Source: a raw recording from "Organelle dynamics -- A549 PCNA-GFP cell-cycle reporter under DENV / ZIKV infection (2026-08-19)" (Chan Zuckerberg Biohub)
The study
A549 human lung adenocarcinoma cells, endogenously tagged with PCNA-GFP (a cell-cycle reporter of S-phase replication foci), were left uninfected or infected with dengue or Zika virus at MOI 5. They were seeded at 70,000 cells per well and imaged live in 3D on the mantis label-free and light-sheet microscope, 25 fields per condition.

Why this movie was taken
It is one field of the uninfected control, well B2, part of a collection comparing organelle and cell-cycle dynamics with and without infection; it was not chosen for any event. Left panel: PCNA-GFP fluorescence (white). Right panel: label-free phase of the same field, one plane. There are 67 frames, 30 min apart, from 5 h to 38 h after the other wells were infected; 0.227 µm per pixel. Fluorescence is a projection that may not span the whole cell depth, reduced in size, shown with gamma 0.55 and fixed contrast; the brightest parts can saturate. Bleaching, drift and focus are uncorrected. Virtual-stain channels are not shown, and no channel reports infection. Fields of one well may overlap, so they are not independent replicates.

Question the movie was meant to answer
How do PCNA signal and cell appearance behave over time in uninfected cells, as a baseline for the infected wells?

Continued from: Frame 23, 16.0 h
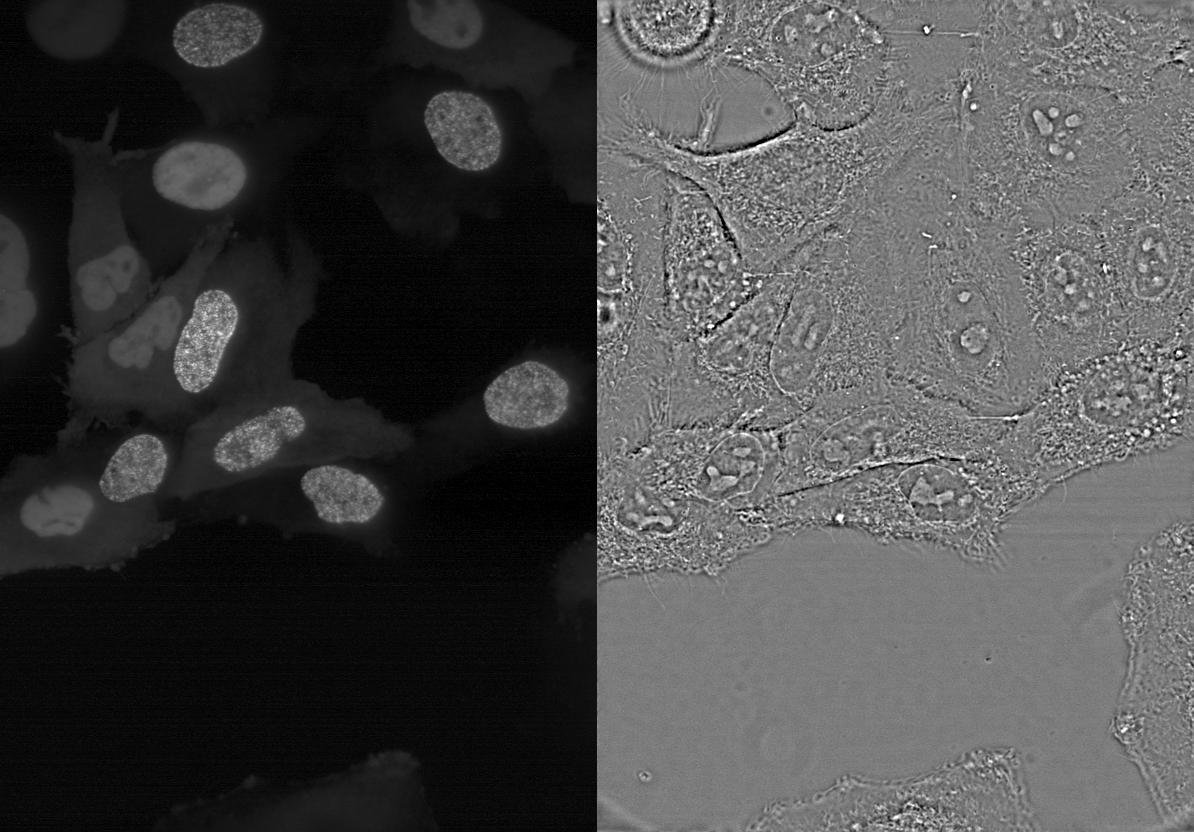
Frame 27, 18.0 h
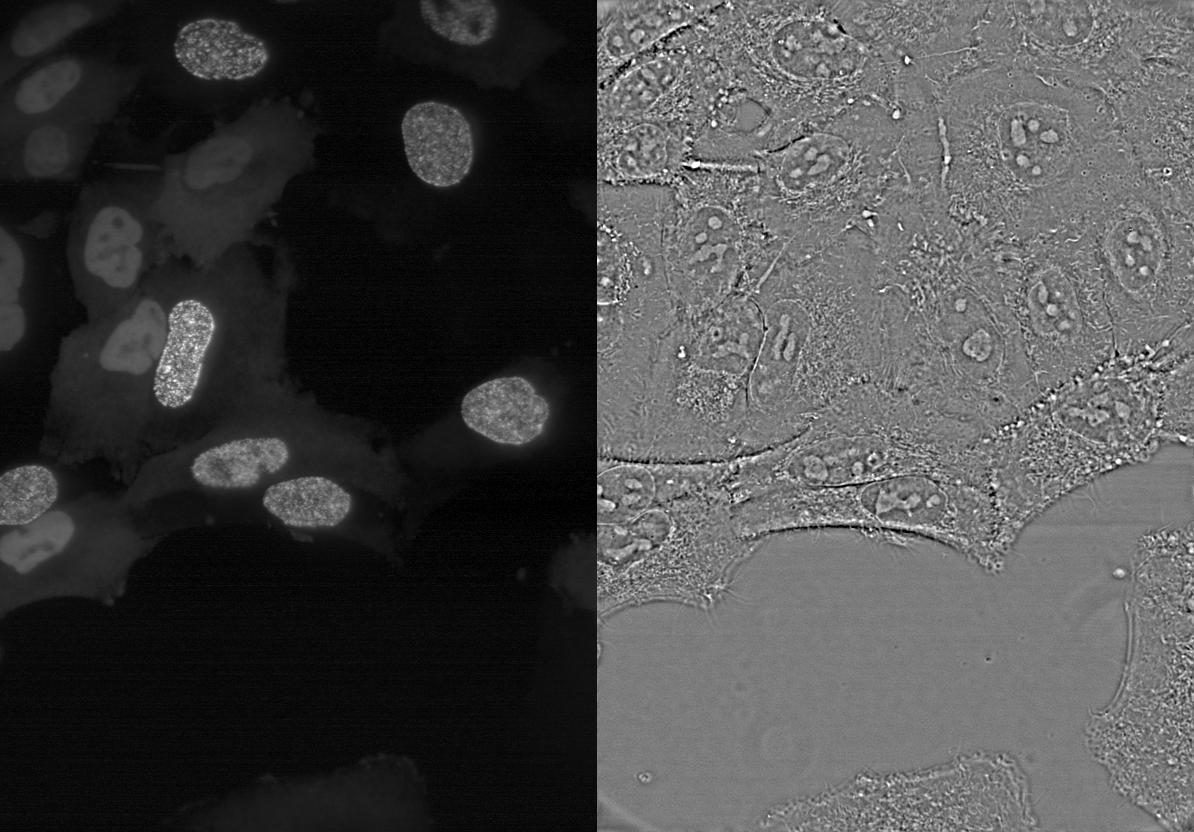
The second G2 cell has divided, about 2 h after the one that finished replicating with it. Its nucleus was intact at 16.0 h, and by 16.5 h the cell had rounded with PCNA uniform throughout, so G2 took about 4.5–5 h, versus 2.5–3 h in the other. By 17.0 h it was two blebbing daughters; they had spread, with dim nuclei, by 17.5 h. At 18.0 h a straight, PCNA-containing strand still links them, probably the intercellular bridge awaiting abscission.

The upper-left mitotic cell also divided: it was blebbing by 16.5 h, and two spread daughters with reformed nuclei are clear by 17.5 h. The daughters born by 15.0 h now have broader nuclei with distinct nucleoli and no foci, consistent with early G1.

At the top, a nucleus diffuse at 16.0 h became granular, then focal, marking another S-phase entry. The later-starting probable sister stays diffuse, so its G1 exceeds 9 h. The free edge has smoothed into concave arcs between anchored points, suggesting contractile tension.

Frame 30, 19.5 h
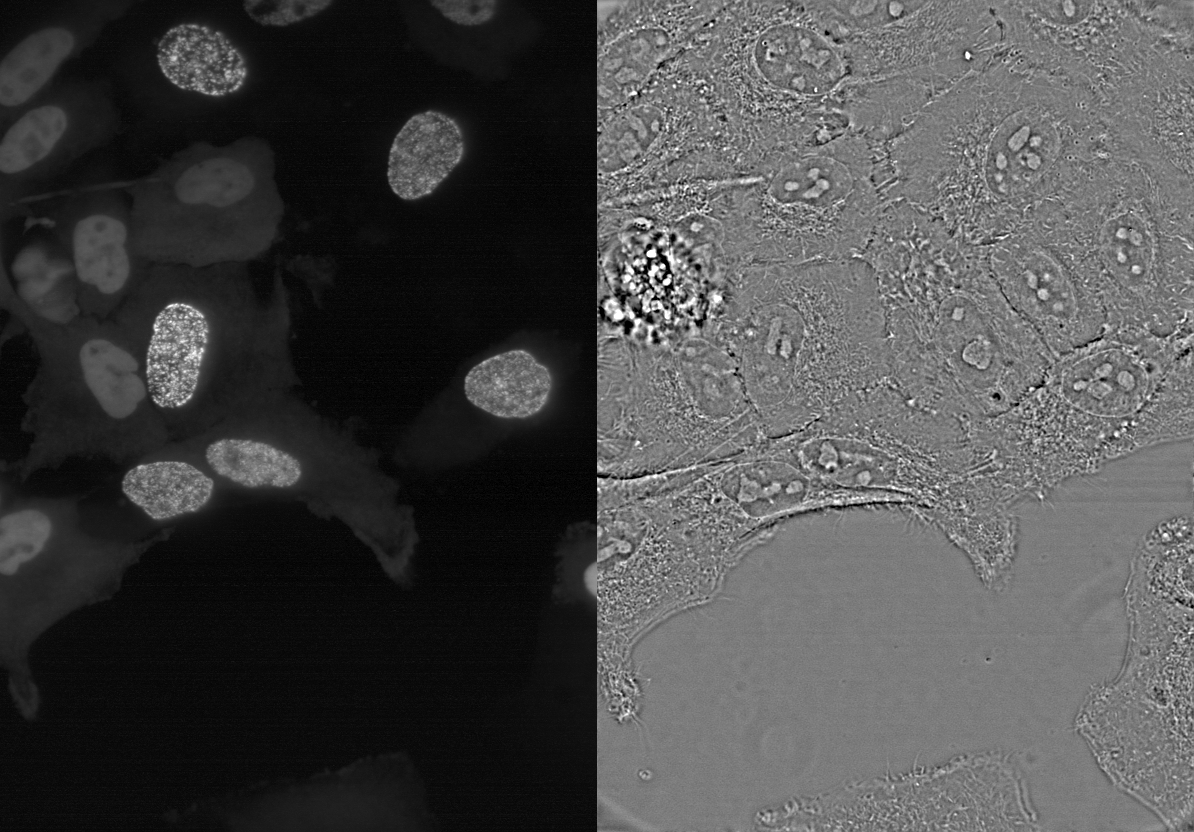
The cells are moving and contracting vigorously without interrupting replication. The rightmost edge cell of the sheet became thicker and covered in blebs by 19.0 h, then flattened by 19.5 h, while its nucleus kept its foci throughout. This second reversible contraction strengthens the view that blebbing here need not mean death. Two neighbouring edge nuclei also slid past each other between 18.0 and 19.0 h, still replicating.

A cell entering from the left contracts more severely. From 19.0 h it is a dense, refractile mass, with a blurred, folded nucleus lacking clear foci. It retains PCNA, which argues against lysis, but contraction and early apoptosis remain possible.

The strand between the latest daughters lengthened as one left the field, and still reaches the other at 19.5 h. This supports an intercellular bridge, uncut at least 2.5 h after cleavage. The remaining daughter's nucleus is clearer, without foci. The topmost replicating nucleus and the elongated mid-sheet one have coarser foci, suggesting S-phase progression.

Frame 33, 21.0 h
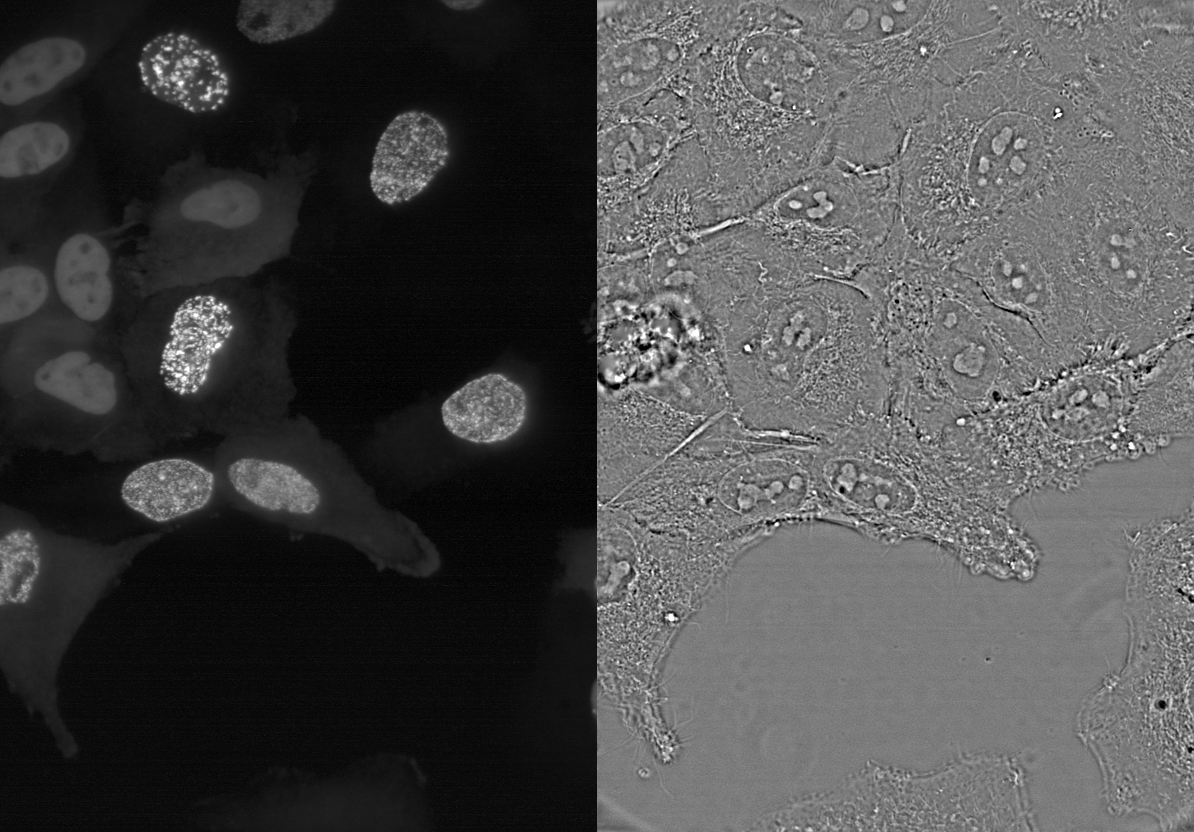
Another daughter has entered S phase while two nuclei move deeper into it. The lobed nucleus at the left edge, probable sister of the daughter that began replicating at 16.0 h, stayed diffuse to 19.5 h, turned faintly granular at 20.0 h and was clearly focal by 20.5 h. Its G1 therefore lasted about 12 h, against 7.5 h in its sister. The uppermost strongly focal nucleus now carries fewer, larger PCNA foci against a darker nucleoplasm, fitting late S, and the elongated mid-sheet nucleus coarsens too.

The two neighbouring free-edge nuclei remain finely focal but started at different times. Since they slid past each other, the left one is the edge cell that began near 10.5 h and the right one is the daughter that began at 16.0 h; the older one already has slightly stronger foci and rim.

The rightmost edge cell blebbed again at 20.5 h and largely flattened by 21.0 h, its foci persisting: repeated reversible contractility.

The contracted cell's fate is unresolved. Its blurred PCNA body was gone by 20.5 h, while its refractile mass flattened unevenly. A smooth nucleus now nearby could mean respreading, or belong to another cell, leaving death possible.

The remaining recent daughter extends ragged lamellae and stays focus-free. Its tether persists in phase, but PCNA in it has faded, so abscission is uncertain.

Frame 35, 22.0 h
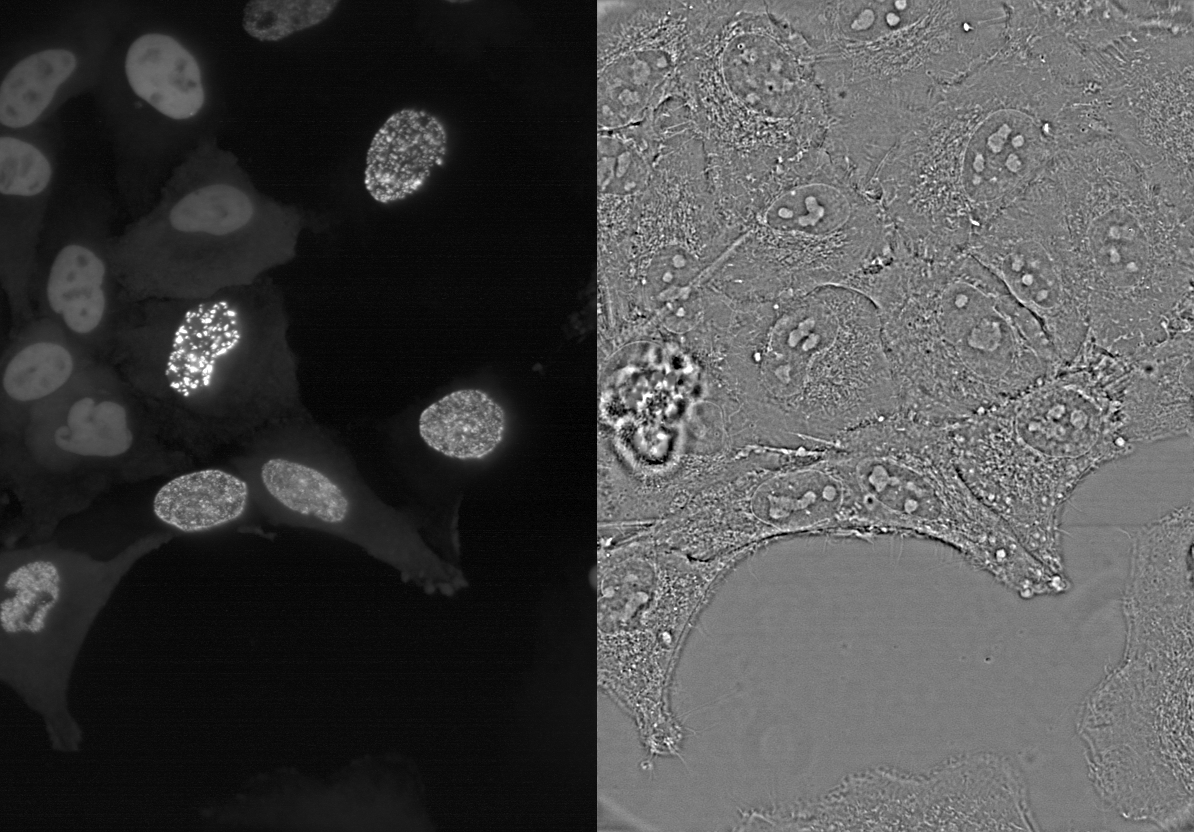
A cell near the top of the sheet has finished replicating within an hour. Its nucleus carried many coarse PCNA foci at 21.0 h, a few puncta over a rising diffuse background by 21.5 h, and smooth PCNA with dark nucleolar gaps by 22.0 h. This is the late S to G2 pattern seen before, probably the last forks terminating and clamps returning to the soluble pool.

The elongated mid-sheet nucleus follows, its foci growing fewer and larger as the nucleoplasm darkens, so it is now probably in late S. The large upper nucleus also coarsens, while the two free-edge nuclei stay finely focal, one with a marked rim.

The refractile, vesicle-like mass rounds up again but moves with an adjacent smooth, intact nucleus. This favours that nucleus belonging to the contracted cell, although the neighbour could be carrying a corpse. The lobed nucleus next to it becomes more deeply indented, perhaps through crowding. The recent daughter remains tethered and focus-free.

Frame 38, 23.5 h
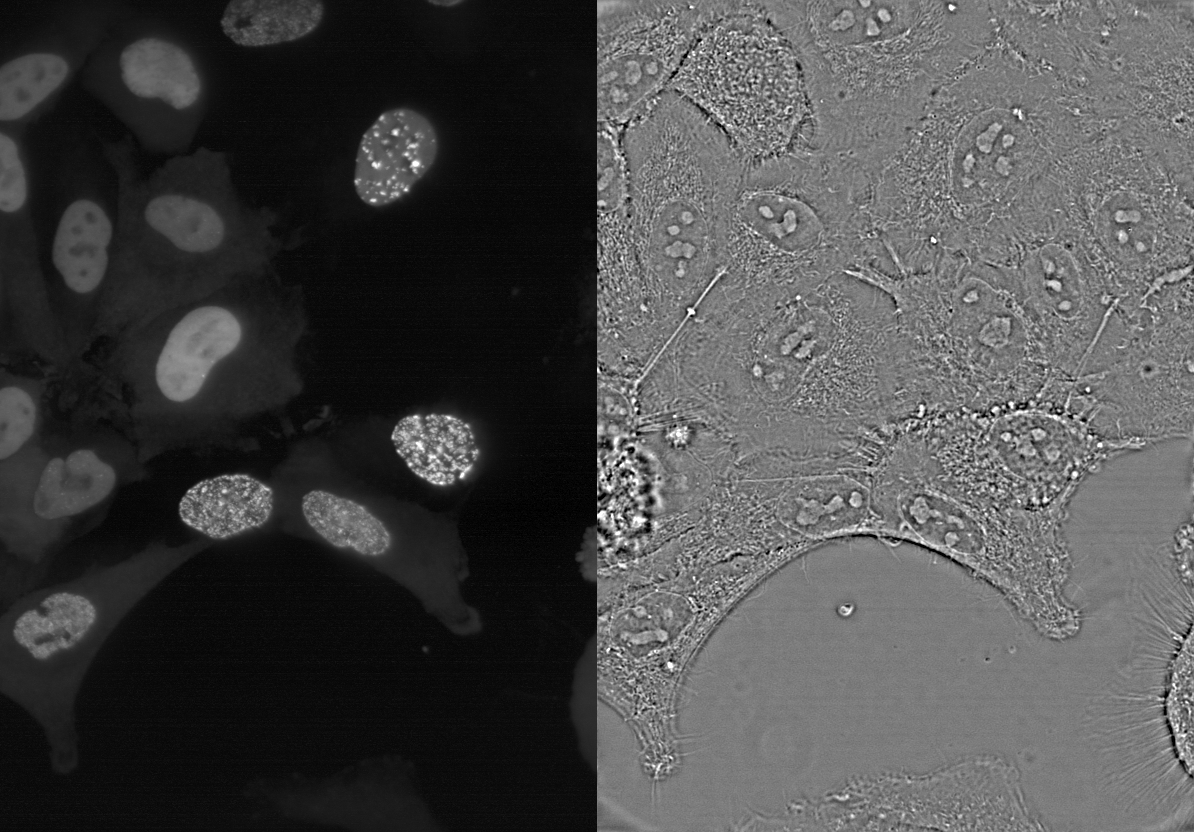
A mid-sheet cell has finished replicating its DNA in a rapid final step. Its coarse late-S foci at 22.0 h collapse to a few puncta over bright diffuse PCNA by 22.5 h, then to almost none. The last clustered forks probably terminate nearly together and return their clamps to the nucleoplasm, putting the cell in G2. This is the once-lobed nucleus that became focal at 6.0 h, so its S phase lasted about 16.5 h. The large upper nucleus follows: by 23.5 h only a few large foci remain over a rising diffuse pool. The rightmost edge nucleus coarsens sharply within an hour, as expected on the way into late S, while its cell contracts again without losing foci.

The cell that reached G2 by 22.0 h abruptly thickens at 23.5 h. Its nucleus is indented but still holds PCNA, so this is contraction or early rounding, not yet envelope breakdown. Across the gap, a spread cell rounds within 30 min, leaving long retraction fibres, and shows faint PCNA without a visible nucleus. This is probably mitotic, though mostly out of view.

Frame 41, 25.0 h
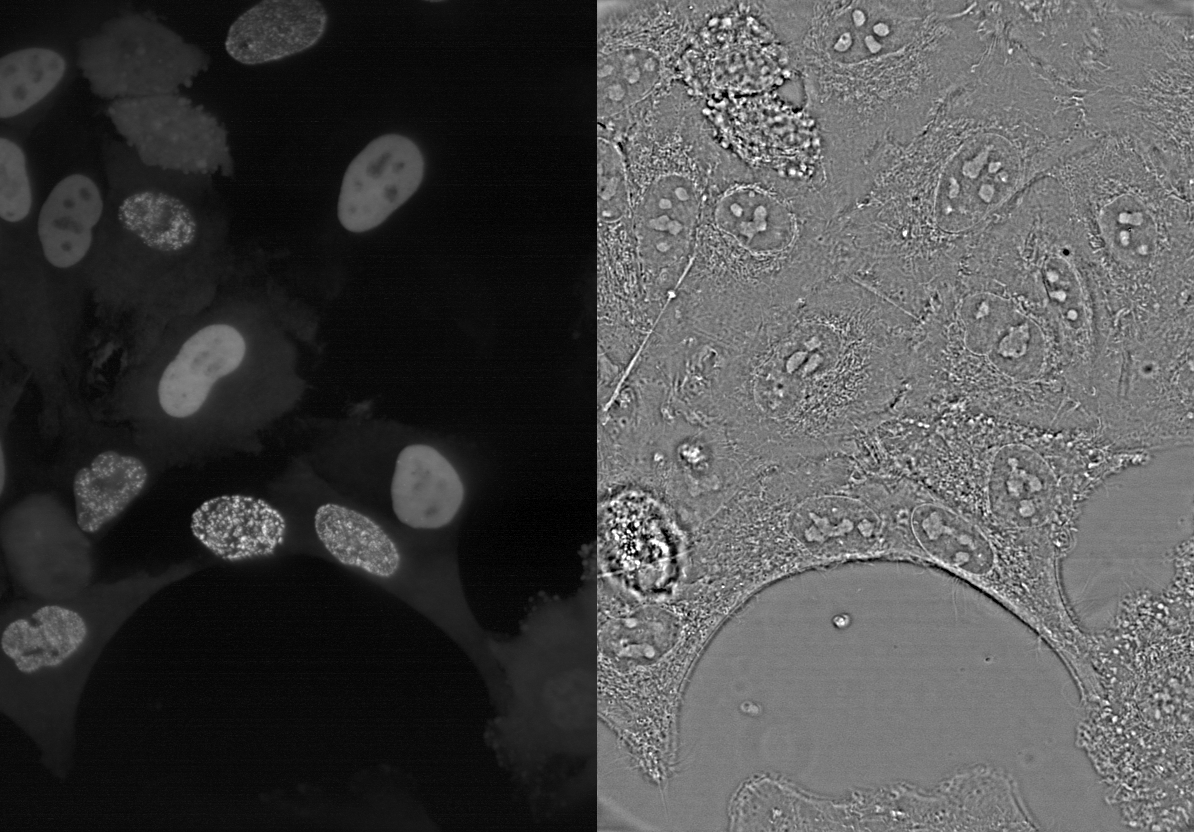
The rightmost edge cell has finished S phase quickly. Its PCNA foci reached their coarsest at 24.0 h, dwindled to a few puncta over bright diffuse PCNA by 24.5 h and were gone by 25.0 h, about 15 h after they first appeared. The large upper nucleus cleared its last foci by 24.0 h, 16 h after it became focal, and both cells are now probably in G2.

Two dimmer nuclei enter S phase together, turning granular by 24.0 h and clearly focal by 24.5 h. Both belong to daughters born in view: the lobed one at the left comes from the division at 15.0 h, a G1 near 9 h, and the other from the division at 17.0 h, a G1 near 7 h. The lobed cell's sister remains diffuse.

The thickened upper cell was indeed entering mitosis. Its PCNA was cell-wide by 24.0 h and it was two blebbing daughters by 24.5 h, a G2 of only about 2 h. Across the gap, the rounded cell blebs, then spreads with a faint nucleus, supporting mitotic exit, though only one probable daughter is visible.

The refractile mass now contains dim, uniform PCNA without a nuclear boundary, while the smooth nucleus remains separate, weakening their earlier link. Mitosis or death with nuclear leakage could explain it.

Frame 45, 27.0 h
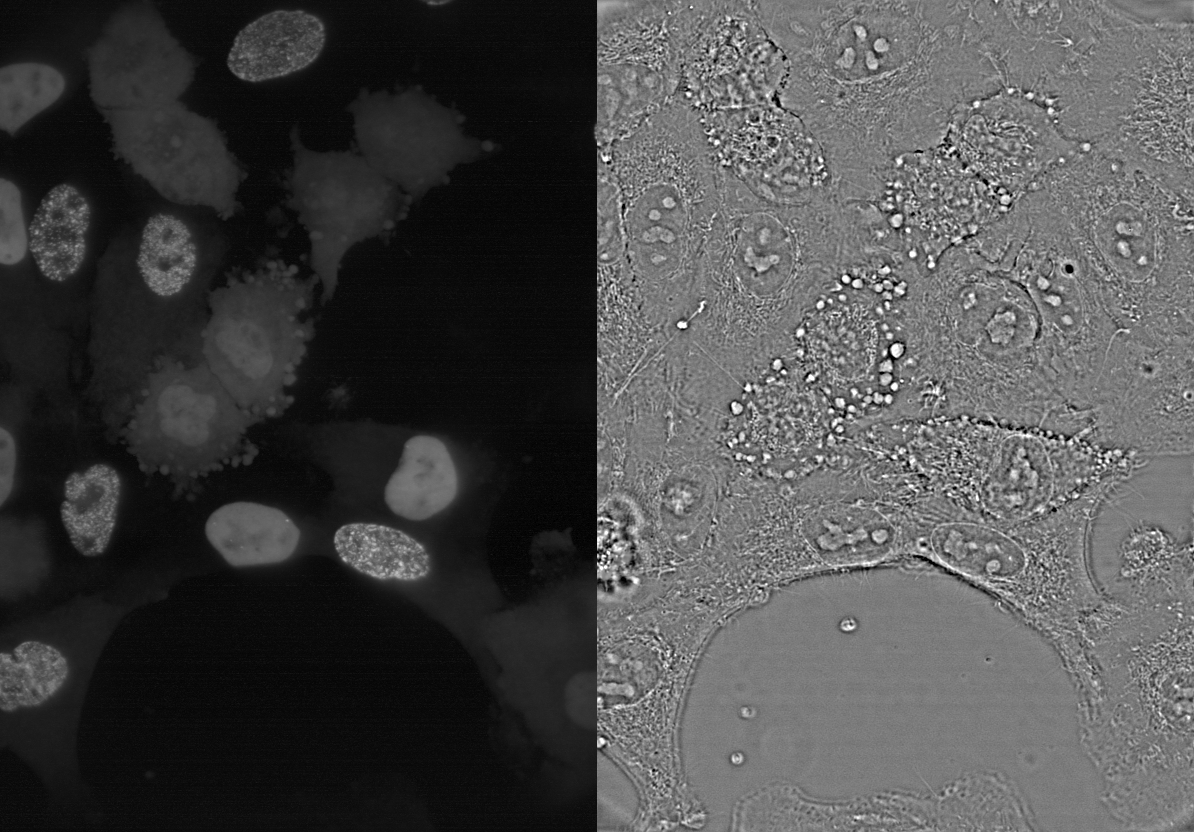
Two G2 cells in the sheet entered mitosis within the same half hour. Both nuclei were intact at 25.5 h; by 26.0 h both cells were round, ringed by retraction fibres, with PCNA cell-wide. The mid-sheet cell had cleared its last foci by about 23.0 h and the upper one by 24.0 h, so G2 took roughly 3 h and 2 h; the unequal G2 lengths brought them into mitosis together. The mid-sheet cell was two blebbing daughters by 26.5 h, when the upper one was only elongating. By 27.0 h both pairs are spreading, but only the mid-sheet pair shows clear PCNA-enriched nuclei, consistent with its lead.

The left free-edge nucleus finished S phase abruptly: its foci became fewer and larger by 26.0 h and had almost vanished by 26.5 h, about 16 h after they formed. Its neighbour, which began at 16.0 h, keeps replicating. The dim bilobed nucleus at the left entered S phase, with faint puncta at 26.5 h and dense foci by 27.0 h. It is the remaining daughter of the division at 15.0 h, so its G1 took about 12 h, against 9 h in its sister.

The refractile mass has produced no visible daughters, making normal mitosis less likely, although it is leaving the field.

